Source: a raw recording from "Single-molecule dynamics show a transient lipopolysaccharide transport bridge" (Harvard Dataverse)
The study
The authors follow single dye-labelled subunits (LptA, B, C, D or E) of the machine that carries LPS from the inner to the outer membrane of bacteria (live Escherichia coli, inferred), using TIRF, which lights only the cell side next to the coverslip. Fast movies are for tracking, slower ones for spot lifetimes.

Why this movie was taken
It is one of many recordings comparing subunits and conditions. Here periplasmic LptA is labelled (yellow to white; tag and exact dye unknown, file name says "JFdye"). Cells carry arabinose-inducible LptC(G153R), a mutant with disrupted binding to LptA, induced according to the file name; other files are uninduced controls. Blue is one inverted phase-contrast still taken about 96 s earlier and repeated in every frame, so it cannot change and may be offset. The movie is the first 150 of 500 frames, 0.10 s apart (0 to 15.2 s), a spot-rich 30.7 µm crop at 0.080 µm per pixel, smoothed, background-subtracted, with fixed contrast and no bleach or drift correction. No stimulus is recorded. Spots may bleach, blink, leave the lit zone or be dye on the glass. Brightness and spot counts are not comparable between movies.

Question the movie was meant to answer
How do single LptA molecules behave, still or moving, when LptC(G153R) is induced, compared with uninduced cells?

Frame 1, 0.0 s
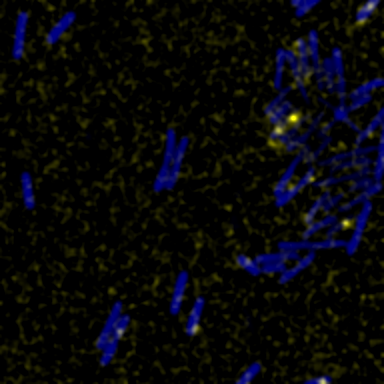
The cells are live rod-shaped bacteria, inferred to be E. coli, which continually ship LPS to their surface. From other work, the inner-membrane ATPase LptB2FG extracts LPS and pushes it along a periplasmic bridge, in which LptC docks to LptA and LptA to LptD, and the LptD/E translocon inserts it into the outer leaflet. LptA is the soluble link: built into a bridge, it should be held nearly still; unbound, it should roam the periplasm, probably fast enough to blur within 0.1 s. LptC(G153R) binds LptA poorly, so, if it takes the place of normal LptC in the transporter, induction could leave fewer bridges and more free LptA, unless the unbridged LptA is degraded, as it is when its docking partners are depleted (PMC8727689). LptA bound to LptD alone could still look still.

At this first moment, labelled LptA appears as a few compact spots, including one near the pole of an isolated rod, one in a neighbouring pair and several in the crowded cluster, while many rods show none above the grainy background. That suggests sparse labelling or few held molecules in the lit zone. The brightest spot, in a gap of the cluster, could be several molecules or dye on glass, since the outlines are older. One frame cannot separate bound from mobile LptA; persistence in place will.

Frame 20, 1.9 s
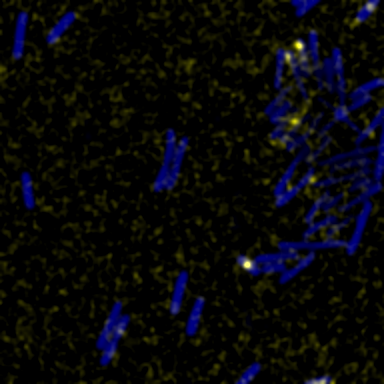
LptA splits into brief and longer-lived signals over these two seconds, as expected if some molecules are held while others move or go dark. Where the tip of one rod of a V-shaped pair meets its neighbours, at the cluster's edge, LptA stays in place from 0.0 s, varying in brightness. In the lower rod pair, dim LptA also stays put, within about 0.1 µm on average, and the signals in the rods at the upper and lower edges last. A bound or slowly moving pool therefore probably remains despite the mutant LptC, on normal bridges or on LptD alone.

Elsewhere LptA is short-lived: one cluster spot is gone by 0.3 s, LptA near the left rods of the cluster is bright only from about 0.5 to 0.9 s, and the polar spot in the short isolated rod shifts slightly along the cell, then vanishes between 1.2 and 1.3 s. New spots appear by 1.6 s in the small rod at the cluster's lower end, lasting to 1.9 s, and at 1.7 s in the upper-left rod, where LptA is weak again by 1.9 s. Capture, entry into the lit zone or dye recovery could start either one. The bright gap signal dims and returns, with nearby spots changing, which argues against one steady aggregate on glass. Induction's effect still needs the uninduced control.

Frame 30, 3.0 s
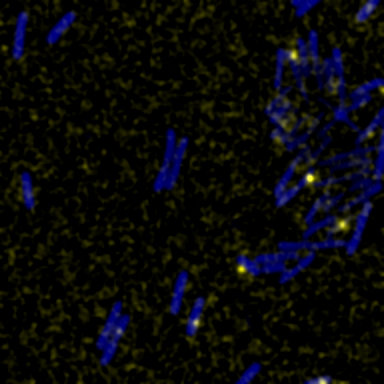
LptA still behaves as a mixture, with some molecules held and at least one moving slowly within a small area. In the upper-middle cluster, LptA brightens and stays within about 0.3 µm from 1.9 to 2.7 s, then mostly disappears by 2.8 s. So abrupt a loss after standing still fits dye bleaching or blinking at least as well as release, so that lifetime may understate binding. At the cluster's top, two LptA signals are seen, one lost by 2.3 s and another about 0.8 µm away from 2.1 to 2.7 s, returning in one frame at 3.0 s. LptA near the meeting rod tips holds position, flickering before becoming bright by 3.0 s.

At the small rod, LptA stays put until 2.2 s, shifts about 0.4 µm toward the cell's edge by 2.4 s, dims, and is bright nearby again at 3.0 s. That is probably slow, confined motion, as if LptA were on a membrane partner such as LptD alone, though movement of the cell itself could look similar.

LptA reappears in the short isolated rod, about 0.5 µm from where it was lost at 1.3 s, and lower in the cluster from 2.9 s, too recently to call captured. The signals in the upper-edge and lower-edge rods and the dim one in the lower rod pair persist.

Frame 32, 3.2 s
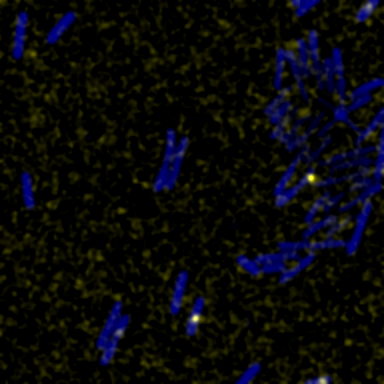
Labelled LptA leaves view in two ways here. At the small rod at the cluster's lower end, it holds position at full brightness through 3.1 s and is gone by 3.2 s. Bleaching or blinking explains so sudden a loss most simply, though release into fast diffusion would look the same at 0.1 s per frame. Lower in the cluster, LptA instead dims and spreads by 3.1 s, leaving only faint signal, and a spot near the cluster's upper rods fades similarly. Those molecules were probably mobile and only briefly slowed, although weak signal alone can make a spot look diffuse.

LptA in the short isolated rod stays for all three frames, brightening and shifting no more than about 0.3 µm, so it is now a candidate for capture by a membrane partner. LptA at the meeting rod tips dims, then recovers in place, which fits blinking of a held molecule better than unbinding and rebinding. The lower-edge signal also persists, as does the dim LptA in the lower rod pair.

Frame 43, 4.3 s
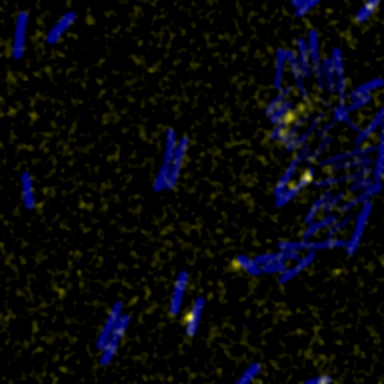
Part of the LptA stays confined while other molecules settle only briefly, so slow and transient states coexist in these induced cells. In the short isolated rod, LptA has now remained for about 1.3 s, wandering roughly 0.4 µm and ending at the cell's edge. That strengthens the case for a membrane partner, perhaps LptD alone, though cell movement could add to the shift. LptA at the meeting rod tips is weaker until about 3.8 s, then brightens and begins to move along its rod, about 0.3 µm by 4.3 s, while LptA in the lower rod pair does not shift. It is therefore retained rather than fixed.

In the upper cluster, LptA near the uppermost rods builds from 3.3 s, holds to 3.9 s and is gone by 4.0 s. Below it, a second spot is compact from 3.5 to 3.8 s, then dims in place while a brighter signal appears about 1 µm away by 4.3 s. It may have been released and slowed again, but a different molecule is equally possible. Weak docking by the mutant LptC could produce such short stops, as could dye blinking. At the small rod's outer edge, LptA returns weakly near its earlier place at 3.4 to 3.6 s, favouring a blink over release at 3.2 s, and again about 0.5 µm away from 4.1 s.

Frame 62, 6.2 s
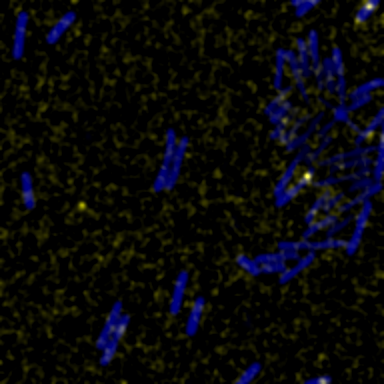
Most of the longer stops by LptA in this interval end, although two sites persist. In the short isolated rod, LptA moves about 0.4 µm inward from the cell edge by 4.6 s, then stays within roughly 0.2 µm to 5.6 s, creeps farther, dims from 5.9 s and is gone by 6.2 s. About three seconds of confinement favours a membrane partner, LptD alone or a bridge; the ending could be release or bleaching. At the meeting rod tips, LptA flickers between 5.3 and 6.1 s without leaving its place, again favouring dye fluctuation in a held molecule, though replacement at the same site is possible. The dim LptA in the lower rod pair does not move.

In the upper cluster, several LptA signals give way to one bright spot by 4.7 s, which drifts about 0.7 µm, weakens and disappears by 6.0 s. At the cluster's top, LptA is held only from 5.5 to 6.1 s, and at the small rod's outer edge it is bright from about 5.4 to 5.9 s, then lost.

A compact spot away from any outlined cell at 6.2 s lies where a weak one showed from 4.3 to 4.9 s, so it is probably dye on glass that blinks. Stillness alone cannot prove binding or reveal the mutant's effect.

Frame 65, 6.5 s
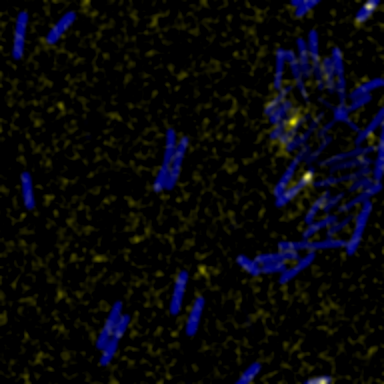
LptA may be slowing into a new stop at the left of the upper cluster, where diffuse signal at 6.2 to 6.3 s becomes a compact spot at 6.4 s that brightens by 6.5 s while staying within about 0.3 µm. A mobile molecule caught by a membrane partner would sharpen like this, because it stops blurring its light during each exposure. Dye recovery or movement deeper into the lit zone could do the same, and two frames are too few to call it binding. About 2 µm below, a second LptA patch appears at 6.4 s but weakens by 6.5 s, more like passing or briefly slowed protein.

LptA at the meeting rod tips dims at 6.3 s and returns in place at 6.4 s, again as expected for a held molecule with a fluctuating dye. The signals in the upper-edge and lower-edge rods also persist, as does the dim one in the lower rod pair.

The off-cell spot is gone by 6.3 s; with its weak showing at the same place from 4.3 to 4.9 s, it behaves like stuck dye that blinks, so on and off switching needs no binding or release.

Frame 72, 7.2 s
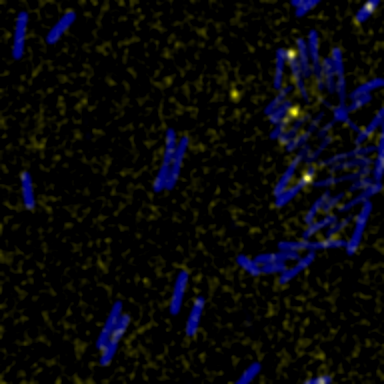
The possible new stop in the left of the upper cluster involves at least two LptA signals, probably separate molecules. The first brightens and stays within about 0.3 µm through 6.8 s, while a weaker one appears roughly 1 µm away at 6.6 s and is as bright by 6.8 s. They merge into one elongated signal at 6.9 s, and a single spot remains from 7.0 s, within about 0.2 µm and closer to the second site. One molecule may have bleached or been released while the other stayed held, but the first could have moved there, or both could now overlap. The net shift therefore cannot be read as one molecule's path.

At the cluster's top, LptA appears by 7.0 s and holds within 0.1 µm for three frames, an early sign of capture by a membrane partner. LptA at the meeting rod tips keeps flickering in place, and the dim LptA in the lower rod pair has still not moved.

A spot appears on bare background at 7.2 s, as bright as many in cells, a reminder that a compact spot is not in itself bound LptA.

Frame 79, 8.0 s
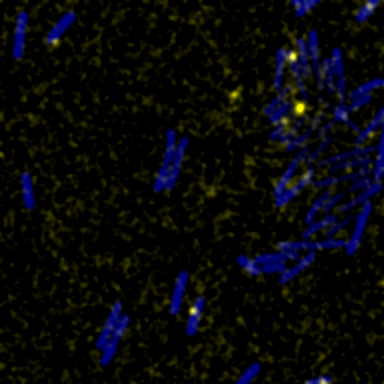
LptA in the left of the upper cluster stays in a slow state without being fixed in place. After dimming at 7.3 s, it brightens and drifts about 0.6 µm by 8.0 s, while LptA at the cluster's top and a spot on bare background shift 0.2 µm or less, so stage drift is not the cause. Slow movement with a mobile membrane partner is plausible, but cell movement or a second, overlapping molecule (the signal is elongated at 7.8 s) could contribute.

LptA at the cluster's top dims from 7.3 s and recovers in place by 7.9 s, supporting a held molecule with a fluctuating dye. At the meeting rod tips, LptA is brightest from 7.3 to 7.6 s and much weaker by 8.0 s; its earlier recoveries make release premature to call.

In the short isolated rod, LptA is back from about 7.7 s near the middle of the cell and brightens in place, an early capture candidate. In the upper-left rod, weak LptA shows near the pole by 8.0 s.

The off-cell spot has stayed in place since 7.2 s, so it is probably dye on glass, and it lasts as long as many signals in cells.

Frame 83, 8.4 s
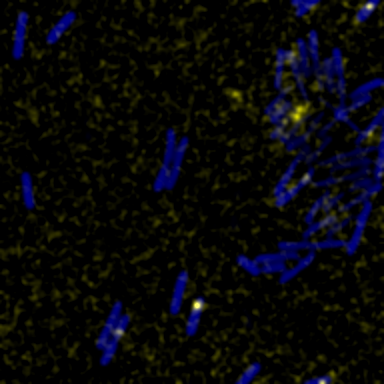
At least two LptA molecules probably account for the bright signal in the left of the upper cluster, because it lengthens at 8.1 s and resolves by 8.2 to 8.3 s into two similarly bright lobes about 0.6 µm apart. Both weaken into patchy signal by 8.4 s, as expected if LptA is freed or starts moving faster, though dye fluctuation or bleaching remains possible. This weakens the earlier reading of a 0.6 µm drift by one slow molecule, since a second dye could have shifted the apparent centre.

In the short isolated rod, LptA persists through a dip at 8.2 s and moves about 0.5 µm toward the nearby pole, while the off-cell spot barely shifts. It is therefore confined but not fixed, probably carried by a slowly diffusing membrane partner, unless the cell itself rocks.

LptA at the cluster's top fades from 8.1 s to a faint haze. In the lower rod pair, the dim LptA that has been present from the start brightens at 8.3 to 8.4 s without moving; it has now stayed within about 0.1 µm for over eight seconds, the most nearly fixed signal in these cells and a good candidate for LptA held in a bridge.

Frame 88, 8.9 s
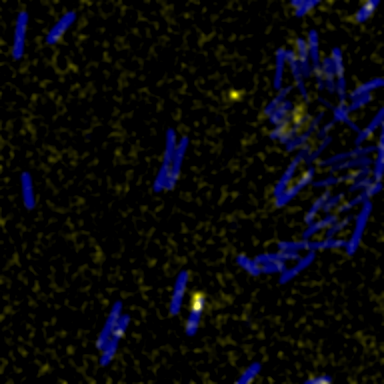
LptA in the short isolated rod has settled into a nearly fixed state, staying within about 0.1 µm near the pole from 8.4 to 8.8 s. After its earlier shift, such a stop fits tighter holding, perhaps by a bridge or LptD, better than steady drift on one mobile partner. At 8.9 s a second lobe appears about 0.7 µm away, at or just beyond the outlined pole, while the first stays bright. A second labelled LptA has probably slowed there or its dye has recovered; one molecule hopping during the exposure is less likely but possible. A second dye could also have contributed to the earlier shift.

In the left of the upper cluster, LptA dims to patchy signal by 8.6 s, sharpens within about 0.2 µm of its earlier place at 8.7 to 8.8 s, then weakens again. This weakens the suggestion of release at 8.4 s and favours a held molecule with a fluctuating dye, though replacement remains possible. In the lower rod pair, LptA dims at 8.6 to 8.8 s and recovers at the same place by 8.9 s, as expected for a held molecule whose dye fluctuates.

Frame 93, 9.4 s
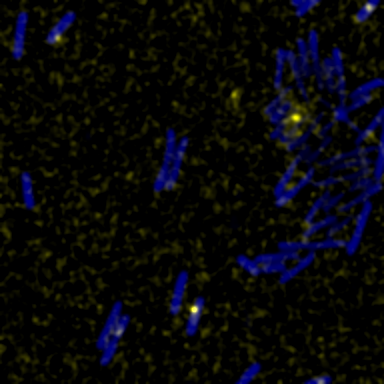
Two LptA signals in the short isolated rod now behave differently, which makes two molecules the better reading and a single hopping one much less likely. The bright LptA moves about 0.4 µm inward from the pole by 9.2 s, then stays within roughly 0.15 µm. The weaker one keeps its place at or beyond the pole while dimming, and is lost by 9.3 s through bleaching, blinking or release. The nearly fixed state described at 8.9 s was therefore only a pause: this LptA is confined but moves in steps, probably with a mobile membrane partner. The second signal stays still, which argues against cell rocking if it lies in the same cell, but it could be dye on glass.

In the left of the upper cluster, patchy LptA sharpens again by 9.3 to 9.4 s near its earlier place, favouring a held molecule. In the lower rod pair, dim LptA still holds the place it has kept since 0.0 s, while LptA at the meeting rod tips falls to near background at 9.3 s. In the upper-left rod, weak LptA near the pole, seen on and off since 8.6 s, brightens at 9.4 s close to where brief signals showed at 1.7 to 2.3 s and at 8.0 s, a tentative sign of retention there.

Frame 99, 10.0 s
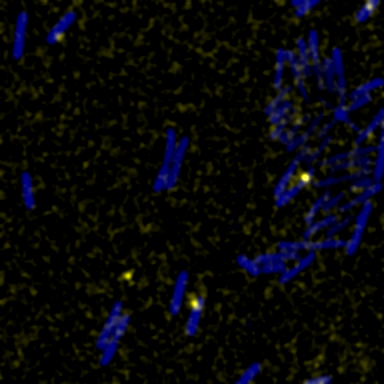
LptA in the left of the upper cluster ends a quiet stop: it stays within about 0.2 µm through 9.8 s, then is lost in one frame, leaving only faint patchy signal. Its earlier recoveries nearby mean this could be another dark period, while bleaching or release followed by fast diffusion would look the same.

At the meeting rod tips of the V-shaped pair, LptA recovers at 9.5 s, falls almost to background by 9.8 s and brightens sharply in nearly the same place by 10.0 s. This is the signal followed since 0.0 s, so a retained molecule with a fluctuating dye fits, although a replacement is possible.

In the short isolated rod, LptA dims from 9.6 s while shifting toward the pole and is bright again about 0.4 µm from its earlier place at 10.0 s, consistent with confined motion or with a different molecule. In the upper-left rod, LptA now holds place throughout, becoming a capture candidate; in the lower rod pair it persists, dipping only briefly at 10.0 s. An off-cell spot, present from 9.9 s, again warns that stillness alone does not prove binding.

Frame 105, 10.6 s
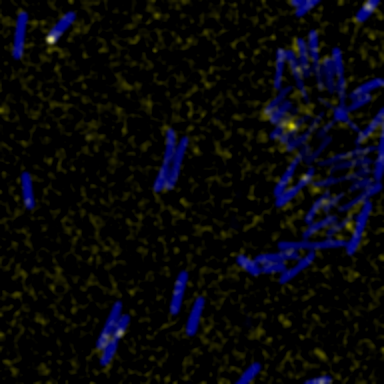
LptA in the short isolated rod makes another near-fixed stop, staying within about 0.1 µm from 10.0 to 10.3 s despite a dip at 10.1 s, then loses its compact signal by 10.4 s. A faint patch in the rod at 10.4 s could be LptA released into faster motion, but it is barely above background. The off-cell spot is also lost between frames, by 10.3 s, so bleaching or blinking could account for both.

LptA in the V-shaped pair instead dims in place from 10.2 s and is weak by 10.6 s, consistent with a held molecule whose dye fluctuates. In the upper-left rod, LptA creeps about 0.6 µm to the pole while the V-pair signal barely moves, so it is confined rather than fixed, probably carried by a mobile membrane partner unless the cell rocks.

In the left of the upper cluster, a haze at 10.5 s sharpens by 10.6 s about 0.6 µm from the last stop, possibly renewed capture. LptA in the lower rod pair stays in place, brightening from 10.4 s.

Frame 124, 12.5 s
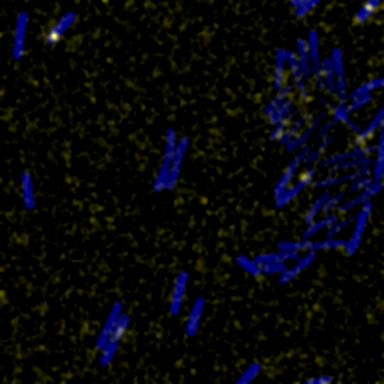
LptA in these induced cells still shows both long confinement and brief stops. In the upper-left rod, LptA has now stayed for about 3 s: it keeps to the pole, dims at 11.2 s, moves roughly 0.6 µm inward by 12.2 s and partly returns by 12.5 s. This back-and-forth fits LptA on a mobile membrane partner, perhaps LptD alone, better than one-way creep, although overlapping molecules could mimic it.

LptA in the V-shaped pair fades and brightens repeatedly in place, which strengthens the case for a held molecule with a fluctuating dye. LptA in the lower rod pair persists where it has been since 0.0 s.

At the cluster's top, LptA is bright at 10.9 s, weak at 11.0 s, bright again about 0.3 µm away from 11.3 to 11.7 s and lost by 11.9 s, probably blinking then bleaching, though successive arrivals are possible. LptA in the left of the upper cluster is compact to 11.1 s, then leaves only haze, so the stop was short. In the small rod at the cluster's lower end, LptA flickers at the pole opposite its earlier signal from 10.8 s and is brightest at 11.6 s, too weakly and intermittently to call capture.

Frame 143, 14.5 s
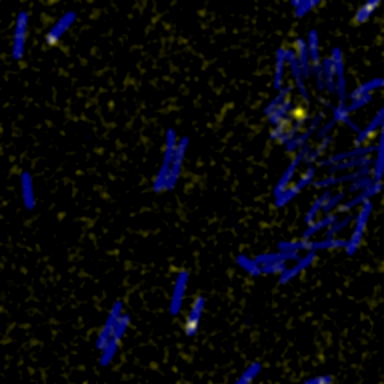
LptA makes a new, confined stop in the short isolated rod below the cluster. There it reappears at 13.0 s and stays within about 0.5 µm through 14.5 s, shifting back and forth near one pole. Slow movement on a membrane partner would fit, perhaps LptD alone, although rocking of the cell could look similar.

In the upper-left rod, LptA moves about 0.5 µm inward while dimming, is not visible at 13.5 s and reappears at the pole by 13.9 s, where it stays to 14.5 s. One confined molecule whose dye blinked is plausible, but a second arrival fits too. In the small rod at the cluster's lower end, LptA brightens strongly from 13.7 to 14.0 s, then fades, a brief stop near where it flickered at 11.6 s.

Beside the left rods of the upper cluster, LptA appears by 14.1 s, then brightens strongly and shifts about 0.5 µm by 14.5 s. The shift argues against dye fixed on glass, though several molecules may overlap. Meanwhile, LptA in the lower rod pair, which had kept its place since 0.0 s, is lost at about 13 s, and in the V-shaped pair LptA is lost by 13.4 s, showing only faintly afterwards. Bleaching, a dark period or release could explain either loss.

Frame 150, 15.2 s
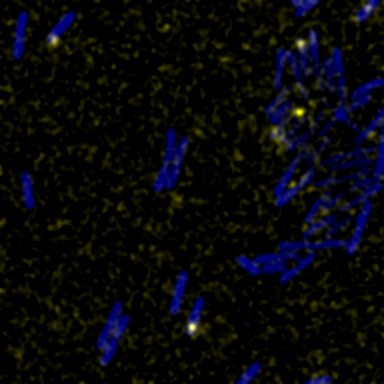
LptA ends the recording still split between held or slowly confined signals and weaker, passing ones. In the short isolated rod, LptA almost vanishes at 14.6 to 14.7 s, then returns from 14.8 s, brightens, and stays within about 0.3 µm of its earlier place near the pole. Beside the left rods of the upper cluster, LptA dims in the same two frames, returns about 0.4 µm away and moves back by 15.2 s. LptA at the upper-left rod's pole stays visible throughout, so a shared loss of focus or illumination is unlikely. Blinking of retained molecules fits best, the second probably on a mobile partner, though replacement remains possible.

About 2 µm from that signal, on the left rods themselves, LptA brightens at 14.6 s and keeps its place, suggesting capture. At the cluster's top it is again compact from 14.9 s, so the loss by 11.9 s need not have been bleaching. In the lower rod pair no LptA returns.

LptA therefore still makes confined stops after LptC(G153R) induction, but these could be on normal bridges or LptD alone, and only comparison with uninduced cells can show whether they became rarer or shorter.

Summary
In E. coli, LptB2FG extracts LPS from the inner membrane and pushes it along an LptC-LptA-LptD bridge to the outer membrane (other work). Bridged LptA should sit still, while free LptA should blur. With LptC(G153R) induced, LptA still made confined stops from 0 to 15.2 s. The most nearly fixed was a dim signal in the lower rod pair, which stayed within about 0.1 µm from 0.0 s until it was lost at about 13 s. At the meeting rod tips of the V-shaped pair, LptA flickered from 0.0 to about 13.3 s and crept roughly 0.6 µm along its rod, mostly between 3.9 and 5 s, while the lower pair's signal did not shift; it was retained but not fixed. Other LptA was confined but more mobile, probably on a membrane partner: in the upper-left rod it shifted about 0.5 µm back and forth from 9.4 to 15.2 s. In the short isolated rod LptA came and went, at 0.0 to 1.2, 2.9 to 6.1, 7.7 to 10.3 and 13.0 to 15.2 s. Upper-cluster signals merged, split and recurred.

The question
This movie answers the question partly. After induction, labelled LptA is neither all free nor all fixed: some holds place (lower rod pair, 0.0 to about 13 s), some moves slowly (upper-left rod, 9.4 to 15.2 s), and some appears only briefly. Normal LptC, if still present, or LptD alone could hold the still molecules. The movie has no uninduced cells, fast free LptA may be invisible, and bleaching or blinking can end a spot as release would. Off-cell spots, one in place from 7.2 to 9.4 s, show that stillness alone is not proof of binding.

In two recordings inferred to be uninduced, tracked the same way, LptA signals on cells also held, with similar typical frame-to-frame shifts (median 0.08 to 0.09 µm, against 0.09 µm here). Tracks lasting at least 2 s were commoner there (about 10% of tracks on cells, against 5% here), the direction expected if the mutant shortens holding. But off-cell spots also lasted longer there (8 to 13% against 2%), and the recordings differ in brightness, so dye or detection could explain the difference. The mutant's effect remains unproven without matched, bleach-corrected track statistics.

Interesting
1. LptA signals recur in the same cells. The short isolated rod has one at 0.0, 4.3, 8.0, 10.0 and 15.2 s, while the central pair shows none above background in any frame. Cells may differ in labelling, LptA level or induction, or in distance from the glass. Recurrence is fairly certain, its cause is not. Imaging total LptA and tagged LptC(G153R) in each cell would test this.

2. LptA sometimes pauses near a pole (upper-left rod and short rod, 15.2 s). LptD-rich or less mobile outer membrane could retain it there, as old outer-membrane proteins are segregated toward poles in growing cells (PMC9242858). Confidence is low, because the sample is small, the outlines are older and the short rod's signal also lay near its other pole at 10.0 s. Pole-normalised maps with labelled LptD would help.

3. The V-shaped pair's signal fades almost to background and relights nearby (9.8 and 10.0 s), yet creeps over several seconds. One blinking dye on a slowly moving partner fits better than a fixed site that recaptures LptA, though movement of the cell or successive molecules remain possible. Dye kinetics in fixed cells and two-colour LptA labelling would separate them.

